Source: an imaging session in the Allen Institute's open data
# A glance can switch inhibitory neurons on and off: somatostatin cells in mouse primary visual cortex

A mouse watches the same photograph flash again and again, and a group of inhibitory neurons in its visual cortex barely responds. Then its eye makes a small sideways jump. On the next flash the cells respond strongly, and they keep doing so for five flashes. The eye jumps back and they go quiet. The picture never changed.

These are somatostatin (Sst) interneurons, often described as cells that pool activity over a wide area of cortex. Such cells might be expected to ignore a small shift of the image. In this session they were sensitive to it. At the extreme, one cell's response to one picture varied about twentyfold with eye position, and 7 of 11 cells had different favourite pictures when the eye pointed left and right. Walking amplified their responses, repetition reshaped them, and a blank screen left them almost silent.

## The circuit and the experiment

Other work has established the outline of the circuit. Sst cells are excited by nearby pyramidal neurons, through synapses that strengthen during a train of spikes, and many inhibit pyramidal dendrites in return (reviewed by Yavorska and Wehr, 2016). They tend to prefer large stimuli and have been proposed to supply the suppression that a surround exerts on the centre of a receptive field (Adesnik et al., 2012). They inhibit, and are inhibited by, a second class of interneuron, the VIP cells. VIP cells favour weak stimuli and Sst cells strong ones (Millman et al., 2020).

The measurements here come from one 75-minute Allen Institute session in a six-month-old male mouse. Sst cells carrying the calcium indicator GCaMP6f were imaged 31 times a second, 275 µm deep in primary visual cortex, probably in lower layer 2/3. Of 17 labelled structures, 11 looked like cell bodies, and these are the cells described below. The other six looked like patches of fibres. Activity is given as ΔF/F, the percentage rise in fluorescence above rest.

The mouse was head-fixed on a wheel. For an hour, one of eight natural pictures flashed for 250 ms every 750 ms, and a lick just after the picture changed earned water. Occasionally a flash was left out. The pictures were familiar from 41 earlier sessions. Five minutes of grey screen came before and after the task, and ten showings of a 30-second film ended the session.

On this day the mouse did not perform the task. It licked in time for 20 of 303 changes (7%) and for 5 of 45 sham changes (11%). It was not oblivious: its pupil widened by about 7% after missed changes, mostly when it also moved, and did not widen after ignored shams. The session therefore shows the circuit in a well-trained animal that is mostly sitting still and watching.

No cell was unresponsive. Each responded significantly to at least six of the eight pictures, although its weakest picture drew only 3–23% of the response to its best. Responses began 40–90 ms after flash onset.

## 1. Eye position shapes how strongly a picture drives the cells

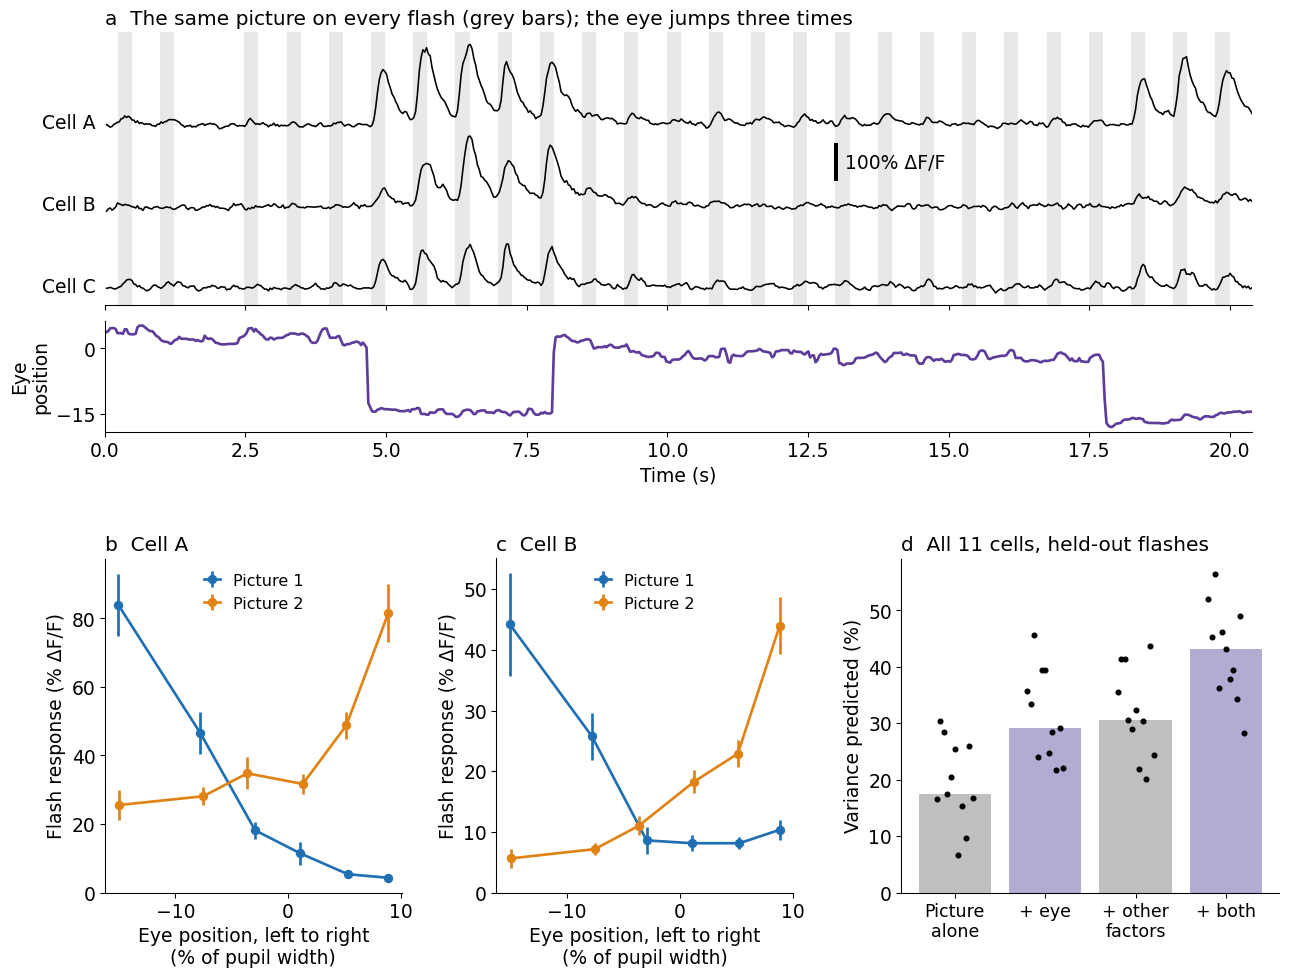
The eye made about two large jumps, or saccades, per minute, mainly horizontally and more than half of them during a blink, and drifted slowly in between. The top panel shows a striking episode, when the mouse was aroused and walking on and off. The cells went quiet when the eye jumped back, although the walking continued. The lower panels show that the effect held across the hour.

Cell A answered picture 1 with 84% ΔF/F when the eye was far to the left and 4% when it was far to the right. For picture 2 the relation ran the other way, 26% on the left and 82% on the right. Cell B showed a similar crossover. Left and right here refer to the camera's view of the eye. Most effects were milder. Between the leftmost and rightmost thirds of eye positions, a cell's response to a picture typically differed 1.5-fold, and more than twofold in 31% of cases, against 4% by chance. Two of the eight pictures supplied over half of the effect.

Across the 11 cells, knowing which picture was shown predicted a median 18% of the variance in single-flash responses, on flashes held out for testing. Knowing eye position as well raised this to 29%. That gain nearly equalled the gain from all the other measured factors together: walking, pupil size, licking, brain motion, repetition and time in the session, which reached 31%. With both, prediction reached 43%. Eye position added 4–17 percentage points beyond the other factors in every cell, more than any of 200 time-shifted copies of the eye record did.

The crossover argues against the dull explanations. Arousal, or a movement of the brain, should push responses to all pictures the same way, yet letting eye position scale all of a cell's responses together predicted only 23%, less than half the improvement. The crossover persisted when the mouse sat still and its pupil was not dilated. The benefit of knowing eye position survived subtracting all the surrounding background fluorescence, and it carried over from either half of the session to the other. When a flash was left out, eye position made no detectable difference to activity.

The probable mechanism is simple. Moving the eye slides the picture across the retina, bringing an effective feature into or out of the region these cells sample. The steepness for some pictures is the surprise. It suggests that their effective input is spatially uneven, or that a threshold turns modest changes in pooled input into large changes in output. The calcium indicator may exaggerate that steepness. The result fits a report that Sst cells are sensitive to how well a stimulus is centred on them (Dipoppa et al., 2018). Receptive fields were not mapped here, so this account remains an inference.

## 2. A cell's favourite picture depends on where the mouse looks

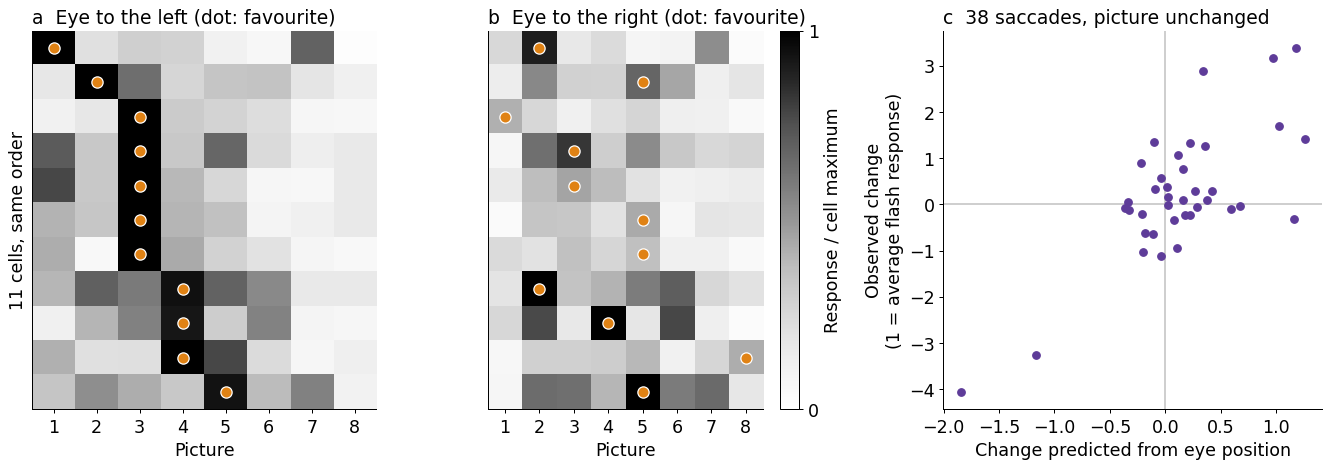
The leftmost and rightmost thirds of eye positions were separated by only 15% of the pupil's width. A rough estimate from the size of the eye puts that on the order of five degrees. Yet the favourite picture differed between the two in 7 of 11 cells, against about two by chance, and in four the same switch appeared in both of two independent halves of the data. At a given eye position, a cell's profile across the eight pictures was highly repeatable, with a median correlation of 0.94. Across eye positions the correlation fell to 0.48.

Together the 11 cells identified the picture on 65–68% of single flashes when eye position was held to one side, against 12.5% by chance. A readout learned on one side scored only 39–45% on the other. Transferring a readout between the early and late session cost only about six points. The cells' code for pictures was thus disturbed more by a glance than by half an hour of elapsed time.

Saccades provide a natural experiment. Thirty-eight cleanly tracked ones fell within a run of one unchanging picture. The change in population response across each saccade followed the change predicted from eye position in other runs (correlation 0.74, or 0.53 without the two largest drops). Responses rose after 20 saccades and fell after 18, so a saccade was not simply an arousing event. What mattered was where the eye landed on that picture.

Several cells changed together: five favoured the same picture with the eye to the left, and only two still did with the eye to the right. The five were scattered across the whole imaged field. They may draw on overlapping pools of pyramidal cells that view the same part of the scene.

Gaze does not explain everything. In marmoset visual cortex, eye movements have been reported to account for nearly all shared variability (Ressmeyer et al., 2026, preprint). Here the flash-to-flash correlation between pairs of cells was 0.30 before allowing for eye position and 0.31 after. Allowing for behavioural state and the other factors lowered it to 0.23.

## 3. The visual response nearly doubles during a slow walk

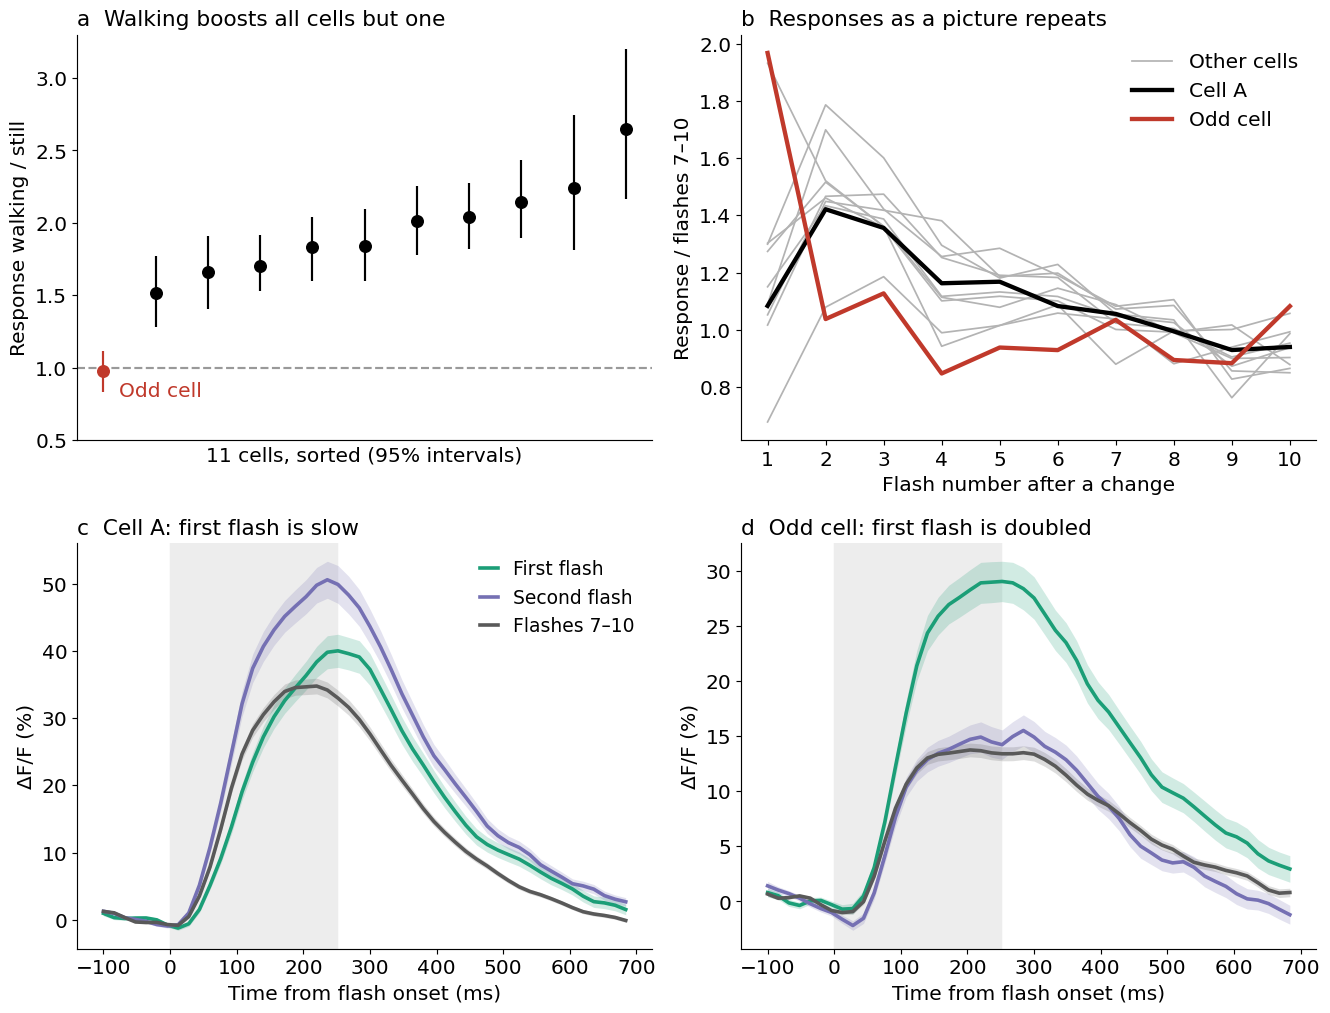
The mouse moved forward for only 9% of the task, typically at about 2 cm/s. For the same picture, eye position and place in the sequence, walking multiplied the population response by 1.85 (95% interval 1.70–2.03). Ten cells were boosted, by factors from 1.5 to 2.6 (panel a). The boost was unchanged when flashes near licks were excluded, and it survived full subtraction of background fluorescence.

Arousal probably accounts for much of it. In the stationary mouse, the median cell responded about 1.3 times as strongly with a wide pupil as with a narrow one, and the population responded 1.6 times as strongly around licks. When walking was compared with stillness at similarly wide pupils, a factor of 1.4 remained, and only about 1.2 once time in the session was also allowed for.

Walking did little without a picture. During the 40 seconds of walking on the grey screen, individual cells shifted by between −6% and +6% ΔF/F, averaging close to zero. These shifts could come from changes in focus: the two largest were in cells whose resting brightness drifted strongly.

Movement and its accompanying arousal therefore acted mainly as a multiplier of visual drive. This runs against the simplest disinhibition account, in which locomotion excites VIP cells and they silence Sst cells. It agrees with reports that locomotion increases Sst activity during visual stimulation (Pakan et al., 2016; Dipoppa et al., 2018). Stronger excitatory input, perhaps helped by acetylcholine, probably outweighs any added inhibition from VIP cells.

## 4. Responses climb for longer when the picture changes

A changed picture drove the population harder than a much-repeated one, but the first flash was not the strongest. Relative to the seventh to tenth flashes of a run, the first gave 1.25 times the response and the second 1.44 times. Eight cells responded significantly more to the second flash than to the first, and responses then declined over several seconds (panel b).

Much of that second-flash peak seems to come from the mouse's reaction to the change. On 116 changes with no lick, wheel movement, gaze shift or pupil dilation, the first flash gave 1.38 and the second 1.26. The decline with repetition remained, and probably reflects adaptation in the excitatory cells that feed these interneurons.

The timing difference was more robust. All 11 cells reached half their peak later on the first flash than on late repeats, by a median of 25 ms. This largely reflects a longer climb to a higher peak. The early response, 60–140 ms after onset, was smaller for the changed picture in four cells (panel c shows one) but larger in two, and the population's was almost unchanged (0.96 times). The lag persisted, at 30 ms, during a 15-minute spell in which the mouse licked only four times. It did not appear when the same picture returned after an omitted flash, so it follows a change of picture and not a pause.

One guess is that each picture primes its own set of synapses onto Sst cells, so that a changed picture must work through unprimed ones. That priming would have to outlast a gap of more than a second. Another is that a change briefly recruits VIP cells.

The cells showed little sign of following the task itself. Their response to a change was no different on the 20 rewarded trials than on misses, though that is a weak test. During the 15-minute lapse in licking, flash responses stayed at 90% of their size in the rest of the hour.

## 5. One cell follows different rules

The cell that walking did not boost (factor 0.98, interval 0.83–1.13) stood apart in other ways. It responded twice as strongly to the first flash of a changed picture as to late repeats, and by the second flash it was already back to 1.04 times the late level (panel d). It also responded 27% more than expected when a picture returned after an omission. One other cell shared the doubled first response and most of the gain after omissions, but that cell adapted gradually and was boosted by walking.

The odd cell was also the only one with appreciable activity on the grey screen, producing 34 of the 39 calcium events detected there. It was a bright, well-defined cell body, and its responses depended on picture and eye position like those of the others.

This cell emphasises the arrival of a picture, whereas most of its neighbours sustain their response over several repeats and scale it with the animal's state. Sst cells are known to include both depressing and sensitising responders (Heintz et al., 2022). This mouse line also labels some fast-spiking interneurons, reportedly 6–10% of the marked cells (Yavorska and Wehr, 2016). The odd cell could be one of those or a distinct Sst subtype. One cell cannot establish a class.

## 6. With nothing to see, the cells fall almost silent

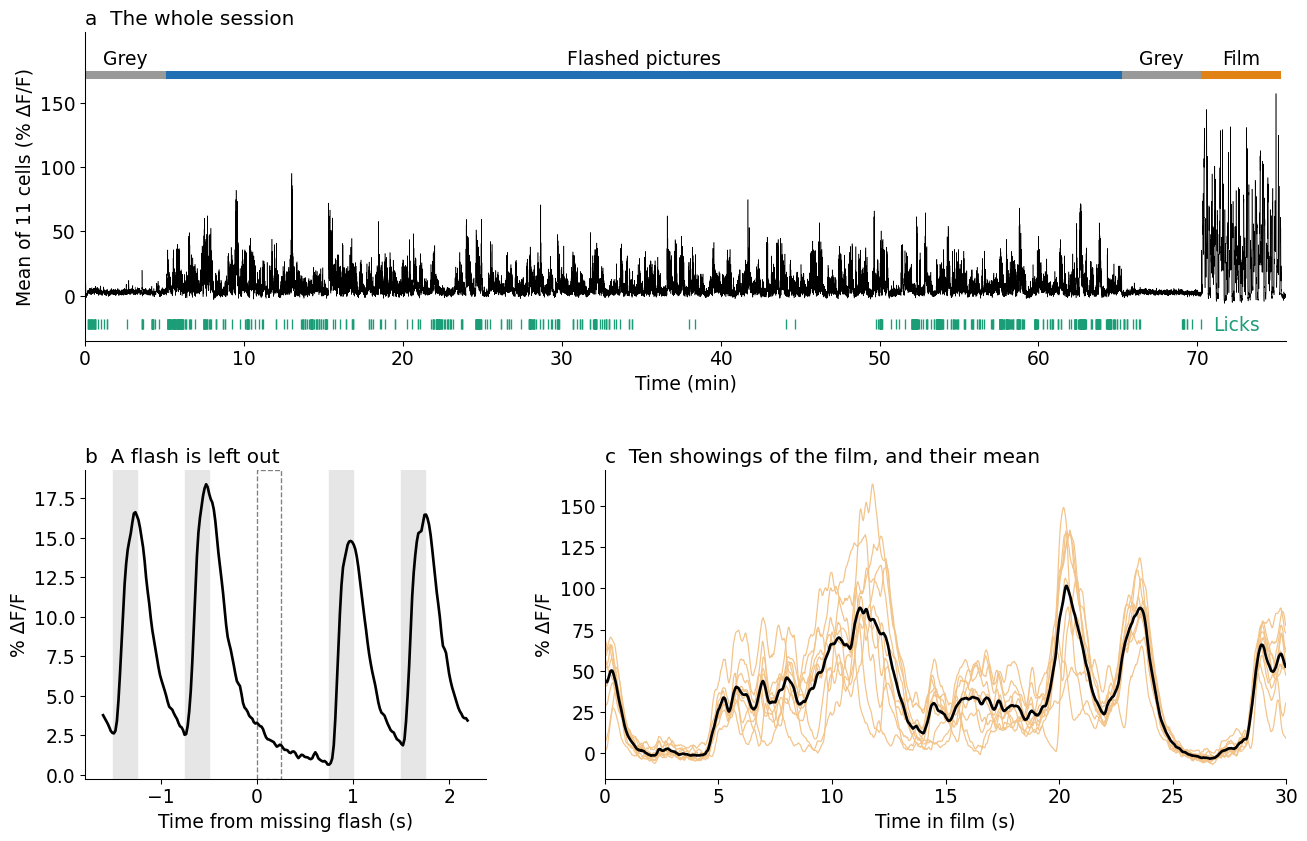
During the task, the average cell produced about seven detectable calcium events per minute. On the grey screen the figure was 0.4, and seven cells produced none in nine and a half minutes. Sparse spikes or steady low firing could have gone unseen, but strong activity generally required a picture.

The cells did not signal absence either. During the 176 omitted flashes, fluorescence continued to decay in all 11 (panel b). No cell showed a clear separate response to the end of a flash, and the population gave no rebound when the hour of flashes stopped. The one exception was a dim patch of fibres, which rose by 3% ΔF/F during omissions in both halves of the session. Its parent cell is unknown.

In other mice doing this task, VIP cells ramp up between familiar pictures and during omissions, and are suppressed when the picture appears (Garrett et al., 2020). The Sst cells here are their mirror image. Mutual inhibition could produce that alternation, but the simple loss of excitatory drive would be enough to explain the Sst silence.

## 7. A film drives them far higher than the trained pictures do

The film produced the largest signals of the day, although the mouse was almost motionless and its pupil was about the same size as in the preceding grey period. It came last, but flash responses had not been growing over the hour. The median cell's average activity above the grey-screen level was 4.3 times that in the task, with a range of 2.5 to 10. Its peak was 3.6 times its average peak for its best picture, though its largest single transient was only 1.4 times its largest in the task. Pairs of showings resembled one another closely, with a median correlation of 0.74, against at most 0.11 when they were shifted in time.

Duration probably explains much of the difference, since flashes filled only a third of the task. The fastest rises over a fraction of a second were about equally large for film and flashes. The film kept the cells climbing for longer, as expected if facilitating synapses and the calcium signal both accumulate sustained input.

Continuous stimulation was not sufficient, however. For two stretches of about three seconds each, together 22% of the film, the population dropped to around its grey-screen level (panel c). Those scenes presumably put little effective contrast or motion in the part of the visual field that the cells sample.

The film also offers a caution about gaze. Two showings were viewed with the eye displaced. One, during which the mouse also walked, matched the average response least well (correlation 0.66). The other matched as well as most (0.88). A moving scene, which sweeps features across the retina anyway, may make exact eye position less important than it is for a still picture.

## What this says about the circuit

In this mouse, Sst activity behaved like a report of how strongly one patch of cortex was being driven at that moment. The picture and the direction of gaze set the drive, walking and arousal multiplied it, and the last few flashes adjusted its size and timing. Weeks of familiarity had not made the response to a picture independent of where the eye pointed.

If these calcium signals translate into inhibition in the usual way, pyramidal dendrites in this patch can pass from weak to strong Sst inhibition in a single glance. That last step is untested, because neither pyramidal nor VIP cells were recorded. The proportions also rest on 11 cells in one disengaged animal, and cells that never became active may have been missed altogether.

